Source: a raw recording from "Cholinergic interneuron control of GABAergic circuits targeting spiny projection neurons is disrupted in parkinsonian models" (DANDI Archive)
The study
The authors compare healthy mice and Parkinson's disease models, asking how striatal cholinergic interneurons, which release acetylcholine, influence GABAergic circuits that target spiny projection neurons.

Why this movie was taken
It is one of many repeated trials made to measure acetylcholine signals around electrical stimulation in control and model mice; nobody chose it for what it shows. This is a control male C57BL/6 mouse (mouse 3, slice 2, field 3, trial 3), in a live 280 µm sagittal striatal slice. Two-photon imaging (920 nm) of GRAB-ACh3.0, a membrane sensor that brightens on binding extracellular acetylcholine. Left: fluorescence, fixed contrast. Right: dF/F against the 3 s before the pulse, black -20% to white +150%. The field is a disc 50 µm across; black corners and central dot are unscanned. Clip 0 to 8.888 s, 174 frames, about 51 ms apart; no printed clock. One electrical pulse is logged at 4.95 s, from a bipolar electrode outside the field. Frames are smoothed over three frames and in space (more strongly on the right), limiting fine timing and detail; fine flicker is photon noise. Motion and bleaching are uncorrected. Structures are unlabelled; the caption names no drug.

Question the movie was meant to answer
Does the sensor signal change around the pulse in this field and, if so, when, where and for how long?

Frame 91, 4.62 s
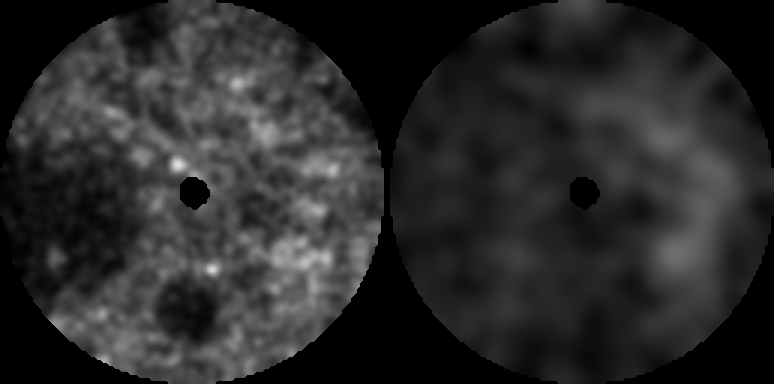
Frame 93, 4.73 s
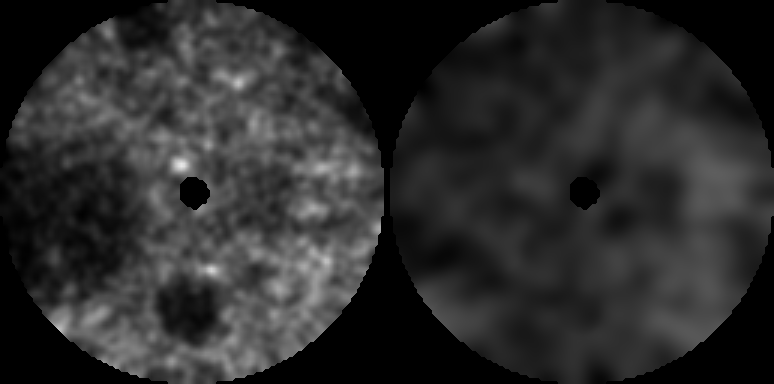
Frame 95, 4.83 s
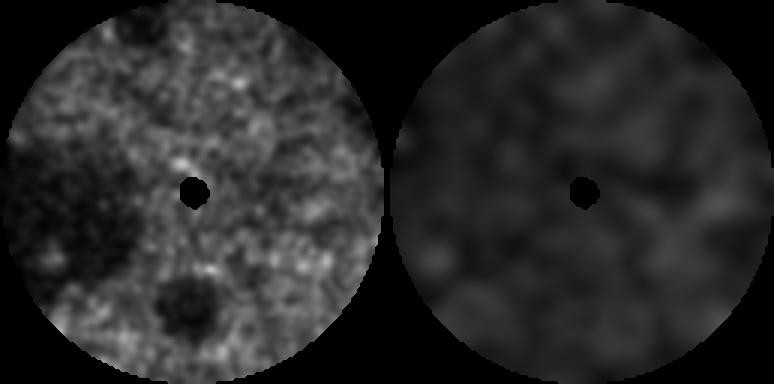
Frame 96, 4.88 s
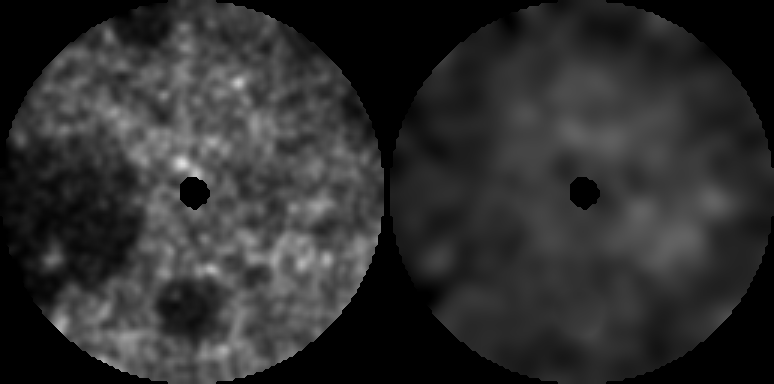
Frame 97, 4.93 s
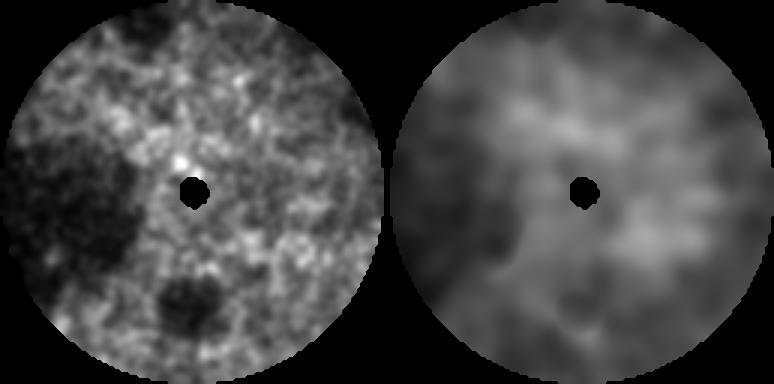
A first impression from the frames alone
Local acetylcholine transient without a logged stimulus, about 0.3 s before the pulse. Seen: the neuropil is quiet at 4.52 s. An arc then averages about 34% dF/F near 4.67 s, about half the evoked size, and halves in roughly 0.1 s. Raw fluorescence rises with it, while the opposite neuropil barely changes. Known: cholinergic interneurons fire spontaneously in slices. Inference: one arbor, or a few nearly synchronous ones, released from many varicosities at once. What is unusual is that one spontaneous event is this large and this sharply bounded after 4.5 s with nothing detectable. An unlogged stimulus or trigger cannot be excluded from one trial.

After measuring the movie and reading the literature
Local acetylcholine flash before the stimulus
About a third of a second before the logged electrical pulse, a narrow band of a mouse brain slice lit up with an acetylcholine-sensor signal about half as strong as the evoked one; this was seen once, in one of six movies (about 48 seconds searched), and its cause was not tested.

Cholinergic interneurons supply the striatum's acetylcholine and fire without being driven (established knowledge). This trial was made to see acetylcholine after one electrical pulse, but a patch of neuropil brightened 0.31 s earlier. It happened once, in 1 of 6 movies; other trials of this field, sodium-channel block, a binding-dead sensor and the stimulator trace were not available. The flash is therefore measured, its cause is not.

The signal is real. In its core it reaches about 35-42% dF/F, half the evoked 83%, and halves in about 0.1 s. Against distant neuropil it stands about 20 SD out, and nothing else at that site exceeds 4.9%. The tissue did not shift. Added to the other five movies, the same event was found every time at full or half size, but mostly missed at quarter size; none of the five has a natural one.

Could processing have made it? The beam spirals inward from the rim, so part of the dark rim in frame 91 is timing. Three-frame smoothing also mixes neighbours, so only frame 93 is clean. There it is a band about 8-9 µm wide whose radius changes from 10 to over 21 µm with angle, unlike a scan ring. It is bounded on both sides over about 120 degrees, but at the lower right it leaves the field. Smoothing sets the fine timing, not the band.

The best explanation is spontaneous release from cholinergic axons, one cell's branches or a few cells together (inference, about 80% for release without a logged stimulus). Its time course broadly resembles the evoked one, and a driven single interneuron is reported to give a signal with this sensor in slices. Evidence against a simple reading: a tonically firing cell should repeat; the event's pixel pattern hardly correlates with the evoked pattern; it depends more steeply on baseline brightness; and a faint rise, up to 3.5%, is present outside the band. An unlogged shock fits poorly with so local a response but cannot be excluded.

I first suggested that the evoked response was not weakened where the flash had been. Rotated control masks differ among themselves by more than the effect (59-72%, core 63%), so that is withdrawn.

In the parts read, the source paper describes only evoked, trial-averaged transients; its figures were not seen. Such an event inside the 1-s baseline lowers this trial's peak from 75 to 70%. The nearest paper, PMC10611775, has driven acetylcholine and spontaneous dopamine events in slices. What is left as new is one mapped, unstimulated acetylcholine event.

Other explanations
Unlogged electrical event or stimulator handling: about 12%. Against: the logged pulse lights all neuropil, this a band; absent in 5 of 5 movies. For: lead of about six frames, and a weak shock could recruit one axon. Cannot be tested here.
Other drive (astrocyte, ectopic, spike-independent) or a non-ACh change of fluorescence: about 6%; untested.
Light leak, laser or detector fluctuation, splice: about 1%. It would follow scan time and give a ring at constant radius; the band's radius runs from 10 to over 21 µm with angle and it persists over frames 91-94.
Motion or focus: about 1% (lateral shift at most 0.2 displayed px; axial motion not measured directly, though dark zones keep their brightness).
Photon noise: below 1%.
Arc made wholly by the spiral scan: rejected; part of the frame-91 outer edge is scan timing.

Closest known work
PMC10611775 (opened by keyword passages; figures not seen), the nearest: in slices, a single driven CIN reliably releases ACh seen with GRAB-ACh3.0 (Supp. Fig. 2b); dopamine events, evoked plus spontaneous, at about 1 per minute; ACh waves in vivo. Same: sensor, slice, local cholinergic release. Differs: their ACh events in slices are driven and their spontaneous slice events are dopamine. Left as new: one unstimulated ACh event in a slice with its extent mapped.
PMC8878708 (opened by keyword passages): model of striatal ACh release and diffusion, with spatially specific signals around single sites; no such recording in what I read.
PMC12711930 (abstract only): heterogeneous striatal ACh in behaving mice.
PMC11577008 (abstract only): astrocytes can excite cholinergic interneurons; a possible trigger only.

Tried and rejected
Arc as pure scan artefact: rejected after calibrating scan direction and measuring frame 93 alone.
'Bounded on every side': rejected; the band leaves the field at -60 to -30 deg.
'No local depression of the evoked response': withdrawn. Net evoked increment is 63% in the core, against 59, 72 and 62% in mirrored or rotated masks, and the same mask is 9 points higher than the rest in other5, with no event; position alone shifts it.
'Rate': one event in about 48 s cannot fix a rate, and this movie was put forward because it had the event.
Gaussian-band fit: leaves about half the pixel variance, widths only rough.
Deconvolution amplifies noise; used for display and radius tables only.
Weaker candidates: best in other movies 11.2% (z 5.0, best of 54 masks; other5 frame 34), not accepted.
Literature searches gave no direct precedent; open titles and abstracts only.

